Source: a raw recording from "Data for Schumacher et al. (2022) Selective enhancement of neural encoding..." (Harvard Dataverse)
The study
The authors image neurons in primary visual cortex of tree shrews before and after they learn a fine go/no-go orientation discrimination (135 deg rewarded; 112.5 and 90 deg unrewarded). The deposit holds one example animal, t05, with a task and a passive-viewing recording at each stage.

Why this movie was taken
It is the passive-viewing recording before learning. Layer 2/3 neurons express GCaMP6s (brighter when calcium rises); the animal is awake and head-fixed. Left: fluorescence. Right: dF/F of the same field, black 0.05 to white 1.0, F0 being each pixel's 20th percentile. The excerpt starts 10 s into a 944 s recording: 180 frames, 0.2652 s each, 0 to 47.7 s. No stimulus is logged before 5.9 s; then a 0.5 s grating starts every 1.264 s to the end (34 presentations, each a different stimulus code; orientations unknown). Pixel size not recorded (paper: 1.19-1.85 µm/pixel). Frames were motion-registered, averaged in fours and smoothed, so brief events are blurred; flickering grain is photon noise, and edge lines can come from registration. Not chosen for its content; may be uneventful.

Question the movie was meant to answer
What activity, if any, do these neurons show without and with gratings, before training?

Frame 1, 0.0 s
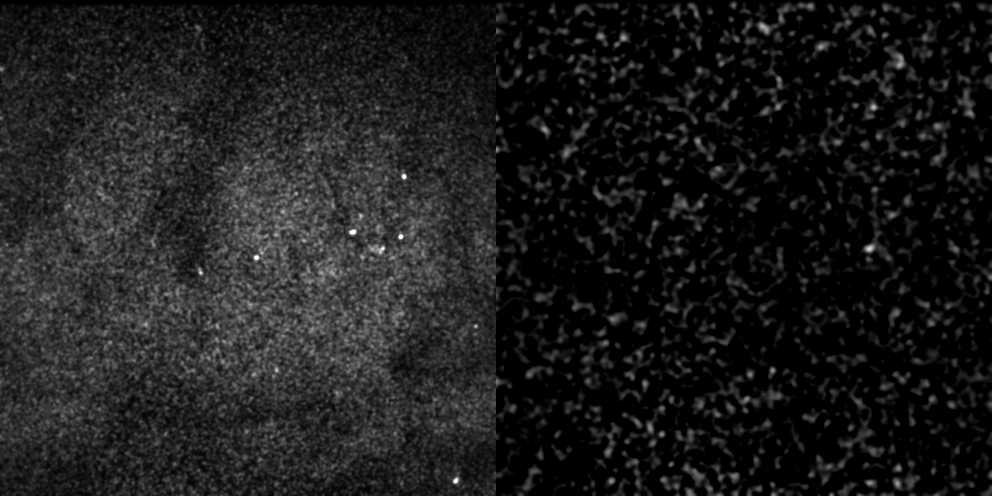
This is a sheet of layer 2/3 neurons in the primary visual cortex of an awake tree shrew, lying among a dense neuropil of axons and dendrites and crossed by blood vessels. When a neuron fires, calcium enters through voltage-gated channels and binds GCaMP6s, which brightens over a few hundred milliseconds and fades over a second or more, so the signal is a slow echo of spiking. From other work, tree shrew layer 2/3 cells are sharply orientation tuned, pooling layer 4 input and local recurrent input, and neighbours tend to share a preference. Each grating should therefore recruit only a subset of cells, and this recording tests which activity is present before training.

No grating has been logged yet, and the population looks largely quiet. Diffuse, dim fluorescence from resting neuropil and cells fills the tissue, interrupted by darker bands that are probably shadows of overlying vessels. The few compact bright spots mostly have no matching dF/F rise, so they are steadily bright: perhaps indicator-filled cells or processes, or autofluorescent material. One small dF/F spot beside that cluster may be a spontaneous calcium rise, though slight tissue motion could mimic it. The remaining grain is photon noise, which could hide weak or sparse firing.

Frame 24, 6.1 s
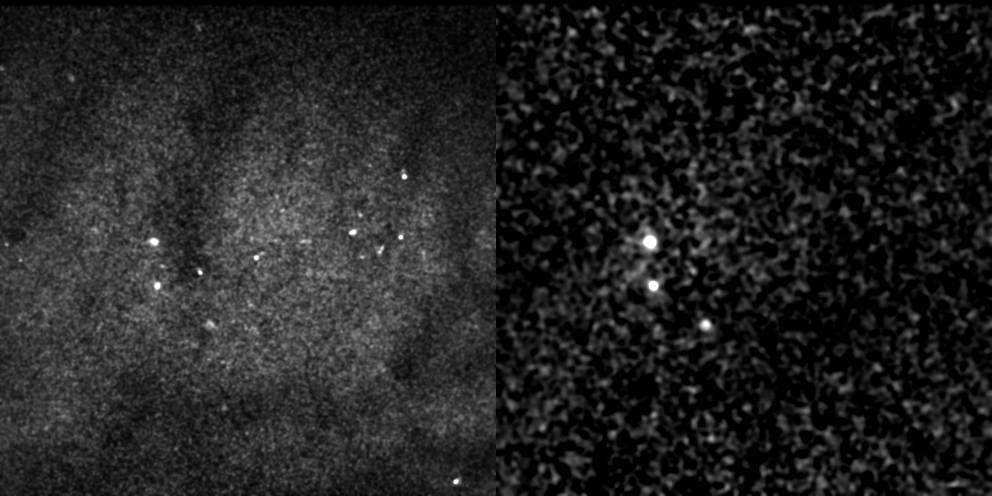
The visual cortex has just begun to respond, probably to the first grating, about 0.2 s after its onset. Two neurons beside the vessel shadow brighten strongly and a third nearby more weakly. None was visibly active about a second earlier, so calcium rose quickly, as expected if each fired a burst of spikes. The steadily bright spots keep their appearance, which argues against a focus shift. The rest of the field stays mostly quiet, so recruitment is sparse. A faint dF/F rise around these cells may be active neuropil, perhaps incoming axons and local dendrites; in mouse V1 such neuropil also answers gratings [PMC5519560]. A single presentation cannot rule out chance spontaneous firing.

Before the grating, the population shows no activity that stands clear of noise or motion. A few small signals appeared at 1 to 2 s and were gone by about 3 s, but most steady spots dimmed together to about half their brightness over the same period, so the brain probably moved and carried other structures into the focal plane. The isolated spot noted at 0.0 s dimmed and partly recovered with the steady spot beside it, so it is more likely a fixed structure shifting than a spontaneous calcium rise. From about 3 s to the grating focus is stable and no neuron rises above the grain.

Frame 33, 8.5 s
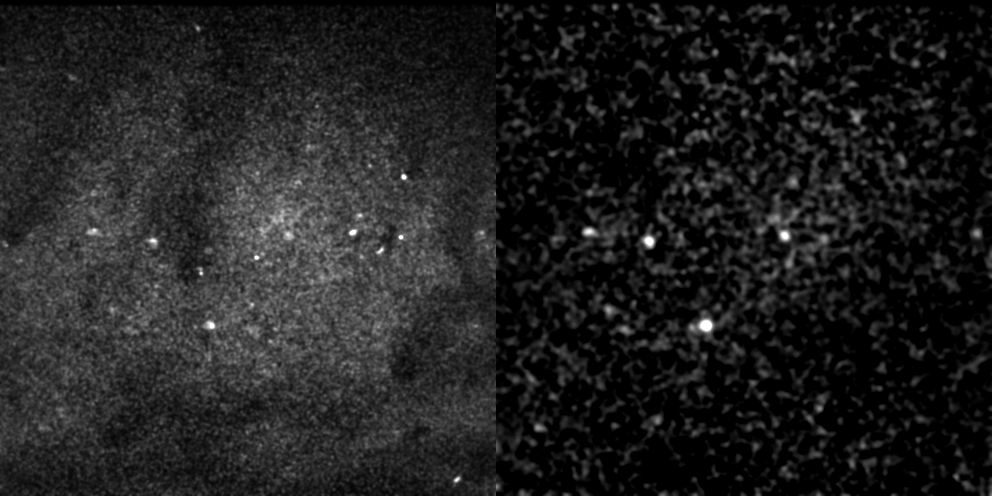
Successive gratings are engaging different, partly overlapping subsets of neurons. The initial pair stays bright to 6.9 s, joined from 6.4 s by a small neuron or process between its members and, more weakly, by a neuron further out and one on the far flank, while the weaker third cell fades. After the second onset, near 7.2 s, two neurons further out on the same side of the vessel shadow become bright by 7.5 s. One of them had already glimmered after the first grating; the other had not. One original neuron dims away, and its partner stays strong to 8.0 s, perhaps through renewed spiking as well as slow indicator decay.

By 8.5 s, those signals are fading or gone. The formerly weak third cell is now the strongest, and another neuron across the vessel shadow has appeared. The third grating starts at about 8.4 s, so it may drive both, but the timing is too tight to exclude spontaneous firing. Faint neuropil signal also shifts across the vessel shadow, as might occur if each stimulus drives a different orientation domain. This turnover fits tuned, sparse recruitment and argues against whole-field motion, but single presentations cannot establish tuning.

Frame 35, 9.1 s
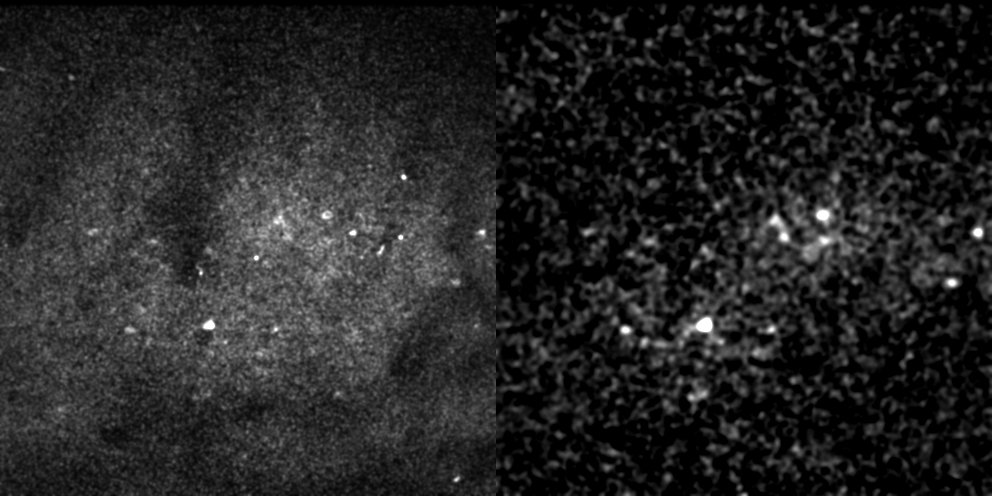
The third grating, on from about 8.4 to 8.9 s, now appears to be driving a larger, more widespread group of neurons, which strengthens the case that the activity at 8.5 s was its leading edge. The formerly weak third cell keeps brightening, consistent with continued spiking and calcium accumulating on GCaMP6s; its signal also broadens, perhaps including proximal dendrite or a neighbour. Across the vessel shadow, the neuron active at 8.5 s is joined by close neighbours at 8.8 s. One of these is weak at first but strong by 9.1 s, with a dim centre in raw fluorescence as expected if the nucleus excludes the indicator. Its late rise could reflect delayed spiking, an offset response or slow indicator kinetics.

Smaller cells on either side of the third cell and two neurons on the far flank also brighten, while the two neurons left over from the second grating fade. Diffuse neuropil signal strengthens around the active cluster, probably from shared local input, with some out-of-focus cell bodies.

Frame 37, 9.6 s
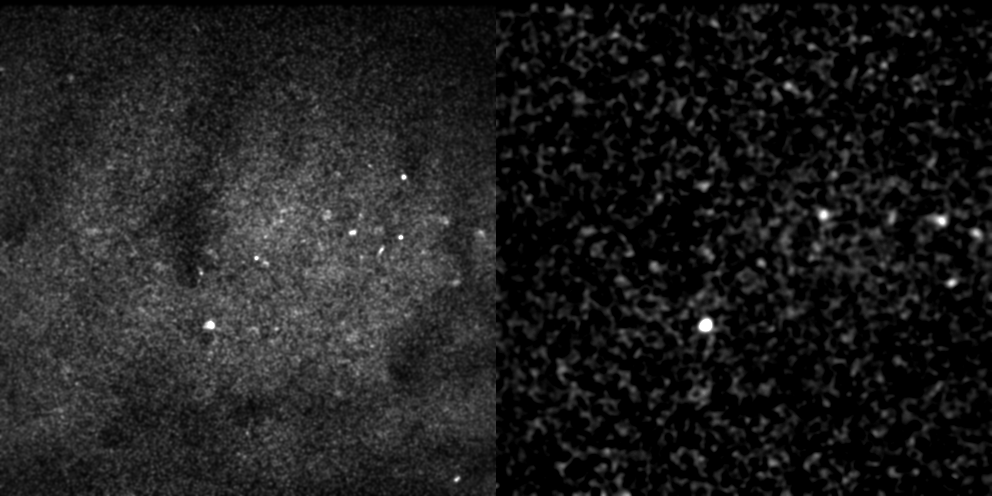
The cortex is relaxing in the blank period after the third grating, which ended near 8.9 s. Several recruited neurons lose their calcium signal quickly: the close neighbours across the vessel shadow and the small cells beside the strongest neuron fade by 9.3 s and are faint by 9.6 s. Diffuse neuropil signal falls with them, as expected if shared synaptic drive has ended. These were probably modest transients that soon drop towards the display floor; the steady spots hold, so lost focus does not explain the fall.

The strongest neuron stays bright, implying a larger calcium load or continued spiking. Its outline shrinks to a compact soma, so the earlier broadening was probably faster-decaying neuropil, dendrite or a neighbour. The ring-shaped neuron and two far-flank cells fade more gradually.

One distant neuron is faint at 9.1 s and reaches its peak only at 9.3 to 9.6 s, nearly a second after the third onset. Because its rise began by about the time the grating ended, a weaker or later spike response seen through slow GCaMP6s and frame averaging is enough to explain it; an offset response or a spontaneous burst remains possible.

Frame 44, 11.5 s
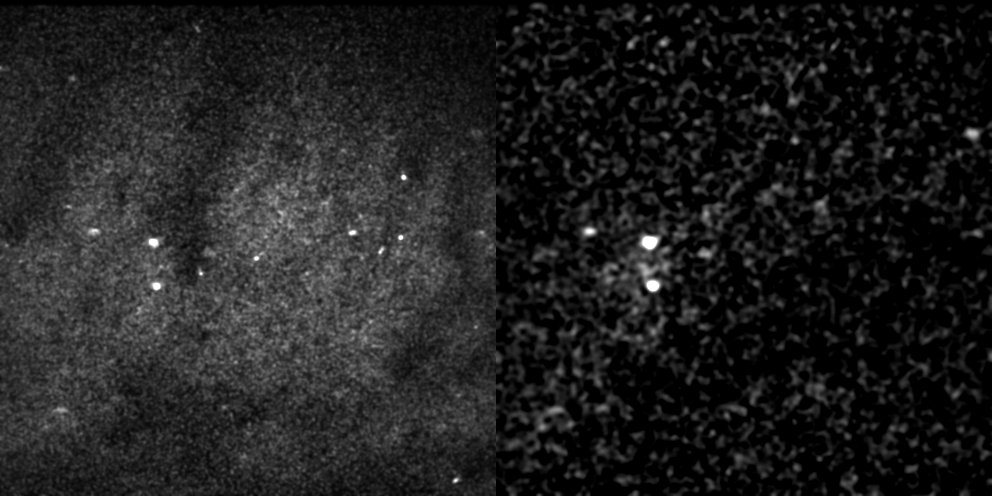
The cortex has moved from a weak response to a strong one, again in different neurons. The fourth grating (about 9.7 to 10.2 s) recruits few cells: one neuron beyond the previously strongest cell rises from 9.9 to 10.1 s, a more distant one joins it, and both have faded by 10.7 s. That strongest cell fades without visible renewal and is near the noise by 10.9 s, a time course that fits GCaMP6s clearing calcium after firing stops.

The fifth grating, on from about 10.96 s, then drives two neurons beside the vessel shadow from background to bright by 11.2 s, so they probably fired bursts. They appear to be the pair that answered the first grating, which would suggest a shared preference. By 11.5 s a neuron further out and one on the far flank join, and diffuse signal grows around the pair, probably locally active axons and dendrites. The formerly strongest cell stays silent, so responses depend on more than stimulus onset; tuning or trial-to-trial variability could explain this.

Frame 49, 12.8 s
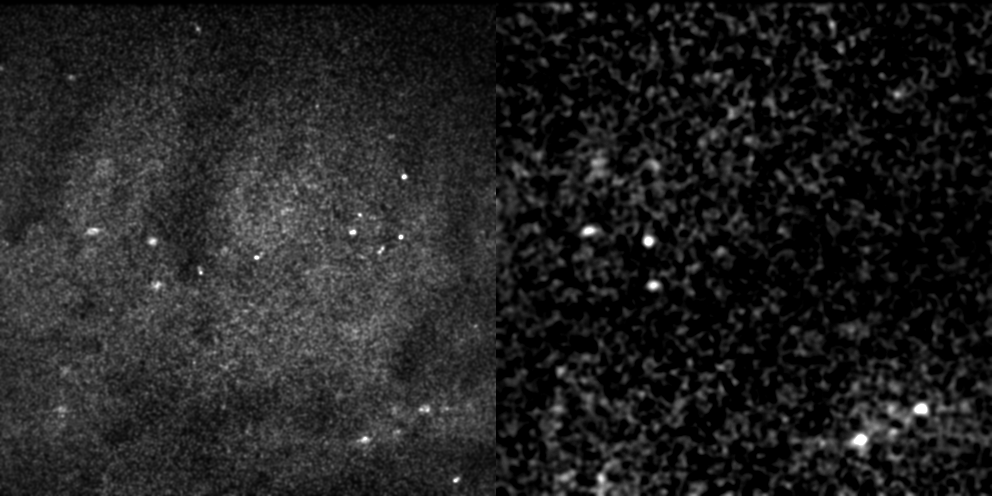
The cortex has shifted its response from the pair beside the vessel shadow to a distant group. The pair stays bright to 12.0 s, then dims and contracts through 12.8 s as GCaMP6s releases calcium, while the diffuse signal around it has largely faded by 12.0 s. That signal was probably neuropil carrying a smaller calcium load. The far-flank neuron is nearly gone by 12.3 s.

The sixth grating (about 12.2 to 12.7 s) then probably drives two neurons far across the field: they are faint at 12.3 s, strong by 12.5 s and still bright at 12.8 s, with growing neuropil signal between them that suggests shared local input. One of the two also answered the fourth grating, so it is not limited to a single stimulus. Each frame averages about 0.27 s and is smoothed in time, so their faint start at 12.3 s needs no firing before the grating.

The neuron further out from the pair dims, then brightens again by 12.8 s. This second rise suggests renewed spiking, so it may respond to both stimuli, perhaps through broader tuning, while the pair shows no renewal.

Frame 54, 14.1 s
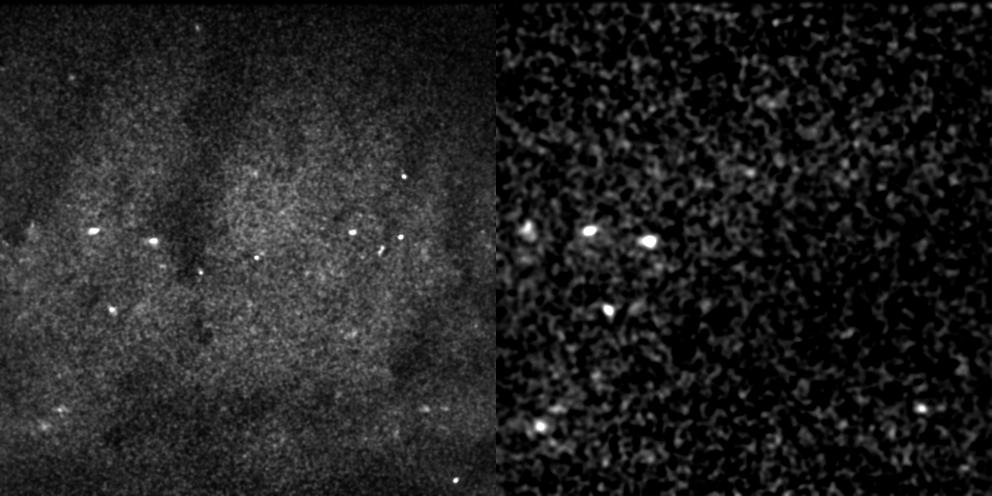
The cortex is switching to a third combination of neurons, and the pair beside the vessel shadow now separates. Both members fade almost to background by 13.3 s as GCaMP6s releases calcium. The seventh grating starts near 13.5 s, and one member rises again by 13.6 s and is intense by 13.9 s, so it probably fired a new burst while its partner stayed silent. This weakens the earlier idea that the pair shares a preference: their tuning may only overlap, or one may respond less reliably.

The neuron further out dims until 13.6 s, then brightens by 13.9 s, its third apparent response in a row, which supports broader tuning or a generally more active cell. Three other neurons on the same side join by 13.9 s, one of them faintly visible at 13.6 s; their stagger may reflect spike timing or response strength.

The distant sixth-grating pair shows no renewal. One fades by 13.6 s, the other only around 14.1 s, probably because it held more calcium or fired longer.

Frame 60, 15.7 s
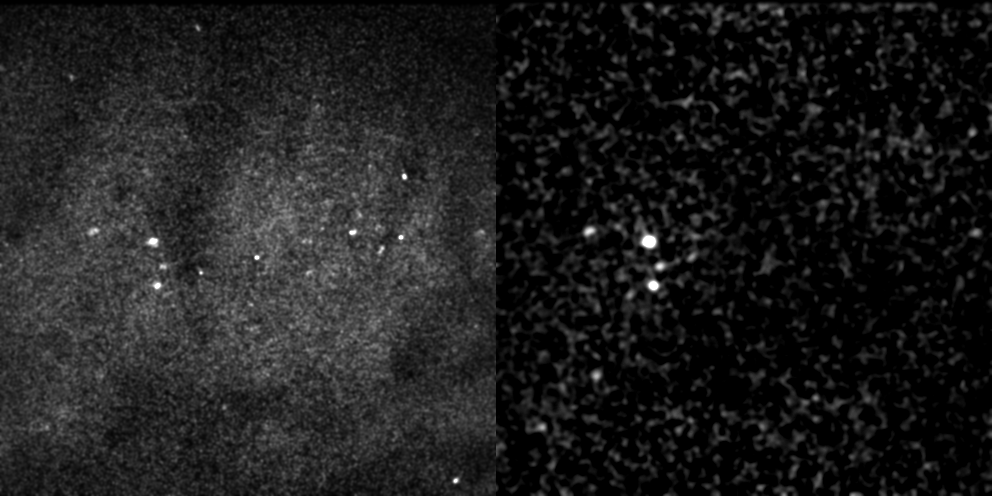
The eighth grating, on from about 14.75 to 15.25 s, reunites the pair beside the vessel shadow. The member already active from the seventh grating dims until 14.7 s, then brightens at 14.9 s and stays at its peak around 15.2 to 15.5 s, so it probably fired a new burst on top of leftover calcium. Its partner, silent to the seventh, is faint at 14.9 s and intense by 15.2 s. This third apparent joint response supports overlapping tuning, with one member responsive to more stimuli, though unreliable firing remains possible.

A small neuron or process between them emerges by 15.2 to 15.5 s. Diffuse signal around the pair grows, then falls by 15.7 s while both somata stay bright, again suggesting that neuropil carries a smaller calcium load.

The seventh-grating cells now part ways. Two fade without renewal, but the one furthest out dims until about 14.9 s and rises again at 15.2 to 15.5 s, as does a weaker cell on the same side, so both probably fired again. The neuron further out from the pair dims more slowly, with only a slight rise at 15.5 s, so a fourth response is uncertain.

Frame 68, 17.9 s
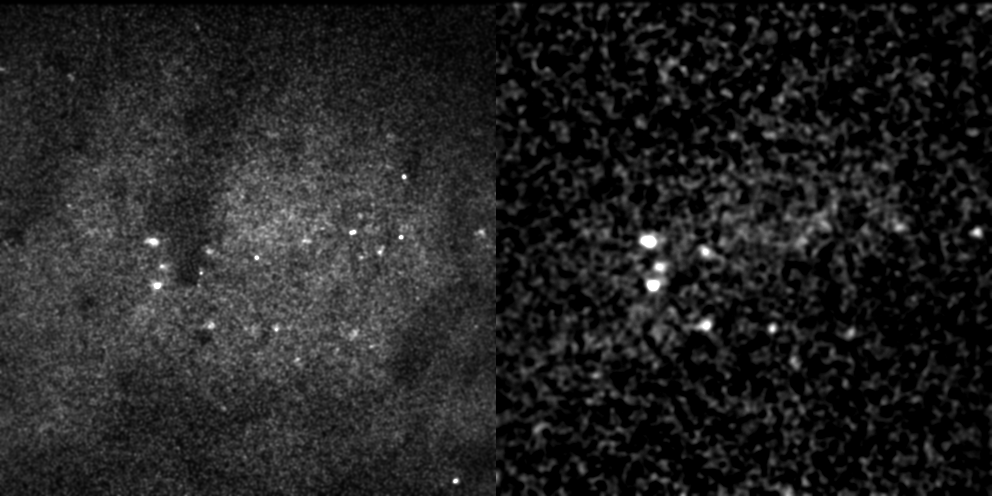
The cortex alternates between two nearly separate groups of neurons. The ninth grating (about 16.0 to 16.5 s) drives one strong cell well away from the pair beside the vessel shadow, the same neuron that rose first to the fourth grating: it goes from background at 16.0 s to intense by 16.5 s, so it probably fired a burst. Faint neuropil signal rises around and beyond it, while the pair fades almost to background by 16.8 s without renewal.

The tenth grating, on from about 17.3 s, reverses this. Both pair members are bright by 17.6 s and stronger by 17.9 s, their fourth apparent joint response, while the ninth-grating cell decays to a trace. The small neuron or process between them again emerges with them, which suggests linked input or wiring. Several cells across the vessel shadow and one on the far flank also join by 17.9 s, some already weakly active at 17.6 s, and neuropil signal spreads widely. The pair's repeated recruitment, with silence in between, favours stimulus selectivity over random firing, though without orientations its preference remains unknown.

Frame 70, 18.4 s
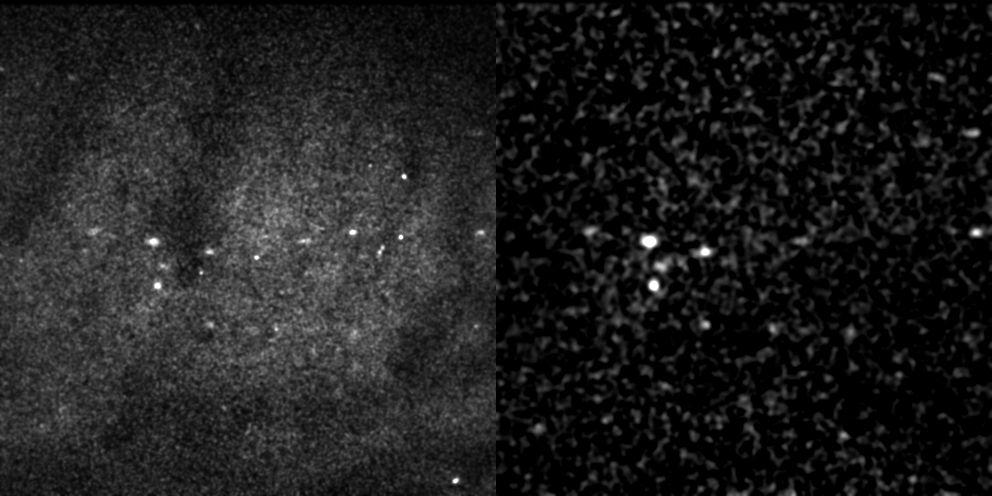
The cortex is in the blank after the tenth grating, which ended near 17.8 s, and activity is narrowing to a few neurons. Neuropil signal weakens by 18.1 s and is largely gone by 18.4 s, as expected once shared synaptic drive ends. Both pair members stay bright, probably because their bursts left a large calcium load on GCaMP6s. The small neuron or process between them holds until 18.1 s, then fades, so it probably carried less calcium. Three cells across the vessel shadow also dim.

Other cells peak late rather than decaying at once. The neuron across the shadow nearest the pair climbs from 17.6 s to a peak at about 18.1 s, and one far-flank cell follows the same course. A second far-flank neuron is just detectable at 17.9 s and clear at 18.1 s. These peaks come about 0.9 s after the tenth onset, much as the same three cells peaked after the first and fifth gratings, so they fit a weaker stimulus response seen through slow indicator kinetics and averaging better than spontaneous firing. The second far-flank neuron has answered most of the gratings that drive the pair, which suggests a shared preference across the field. The neuron further out from the pair also strengthens slowly to 18.4 s.

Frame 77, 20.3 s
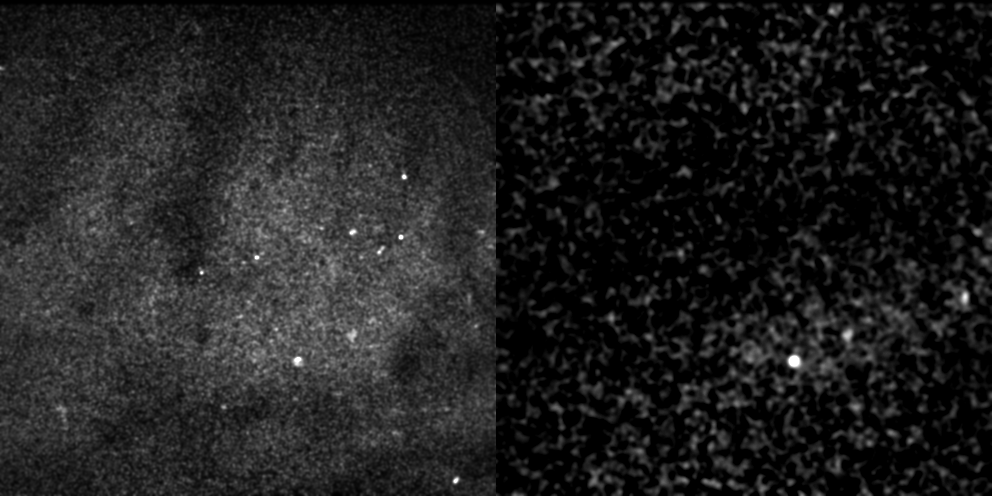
The cortex moves its activity from the pair to two distant groups in turn. The late signals across the vessel shadow and on the far flank decline from 18.4 s and are weak by 18.9 s, roughly halving in half a second. Focus is steady, so this is simply calcium clearing from modest transients once firing has stopped. The pair decays later, nearing background by 19.7 s without renewal.

The eleventh grating (about 18.55 to 19.05 s) probably drives the two distant neurons that answered the sixth: one is faint at 18.7 s and strong by 18.9 s, and the other is clear by 19.2 s. A third neuron nearer the centre and small signals in a row beside them join amid raised neuropil signal, suggesting shared local input. Most are fading by 19.7 s. The return of the same two cells after six seconds of other activity favours a shared preference over chance.

The twelfth grating, on from about 19.8 s, then engages the ninth-grating neuron, between this group and the pair: it is bright by 20.0 s and intense by 20.3 s, with diffuse neuropil signal spreading around it. The neuron near it, active since 18.9 s, stops fading and brightens slightly at 20.3 s, so it may have fired again.

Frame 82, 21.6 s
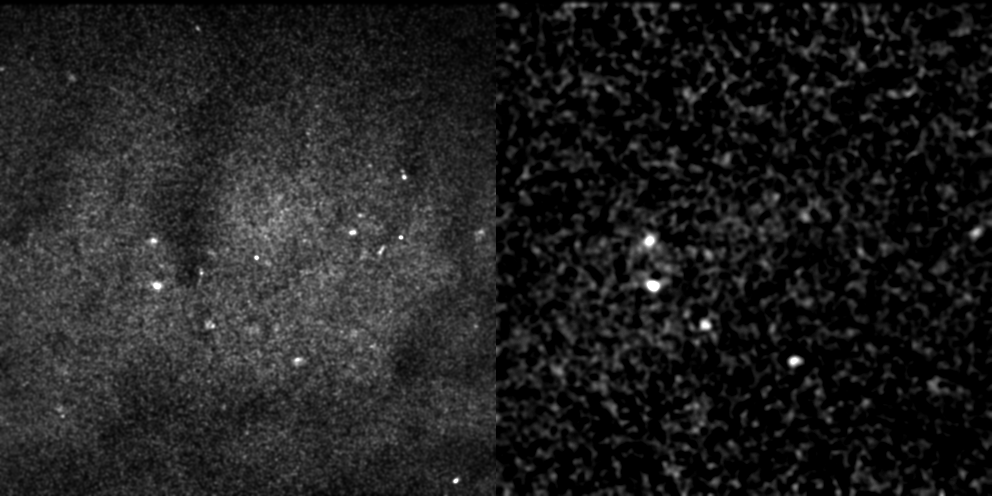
The cortex hands activity from a distant group back to neurons beside the vessel shadow. After the twelfth grating ends near 20.3 s, neuropil signal forms a band from the strongest cell toward the far flank, clearest at 20.5 to 20.8 s, with another small neuron or process emerging in it and far-flank cells brightening at its end. This lag fits GCaMP6s kinetics, and the band may reflect a local population sharing input. It fades by 21.1 to 21.3 s, while the strong soma stays bright and only then shrinks. The weaker neighbour holds steady until about 20.5 s and then fades.

The thirteenth grating, on from about 21.05 s, then drives the recurring pair beside the shadow. One is bright and the other faint at 21.3 s; both are intense by 21.6 s. The third neuron of the first grating brightens alongside them, and diffuse signal grows nearby. This fifth apparent joint response strengthens the case for overlapping tuning.

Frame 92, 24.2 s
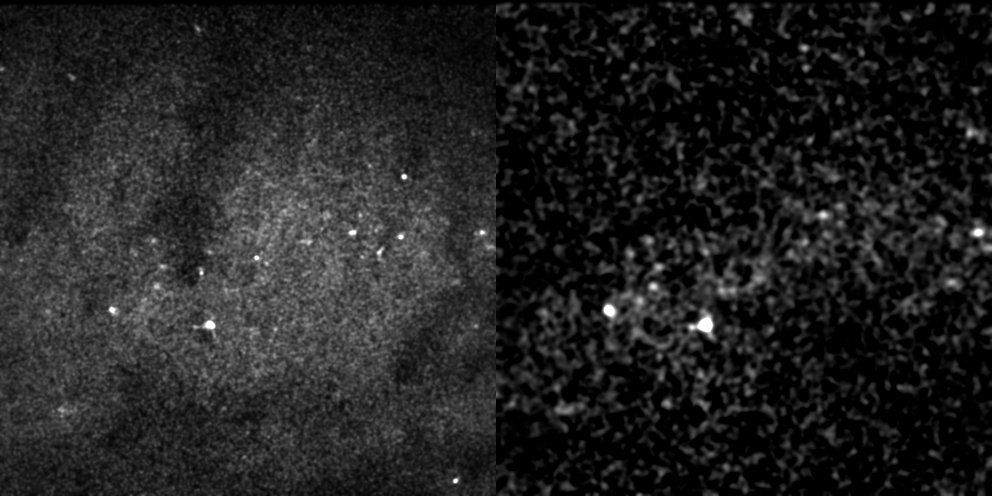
The cortex splits the pair again and shifts its strongest activity to the third neuron. After the thirteenth grating, the twelfth-grating cell fades by 22.1 s, while the pair and third neuron hold calcium to 22.4 s. The fourteenth grating (about 22.35 to 22.85 s) then probably drives new spiking: by 22.9 s one pair member and the third neuron brighten, and a neuron further out, the one that answered the second and seventh gratings, goes from background to intense. The other pair member shrinks to a faint spot by 23.5 s, which supports overlapping rather than identical tuning. Small signals between them, across the vessel shadow and on the far flank appear together and mostly weaken by 23.5 s.

The fifteenth grating, on from about 23.6 s, adds another burst in the third neuron, which is larger and brighter by 24.2 s. Short extensions from its soma are probably calcium-filled proximal dendrites. Neuropil signal spreads from around it toward a re-lit far-flank cell, suggesting widely shared input. The silent pair member glimmers again by 24.2 s, while the other keeps fading. The further-out neuron stays bright without clear renewal, so slow GCaMP6s decay may suffice.

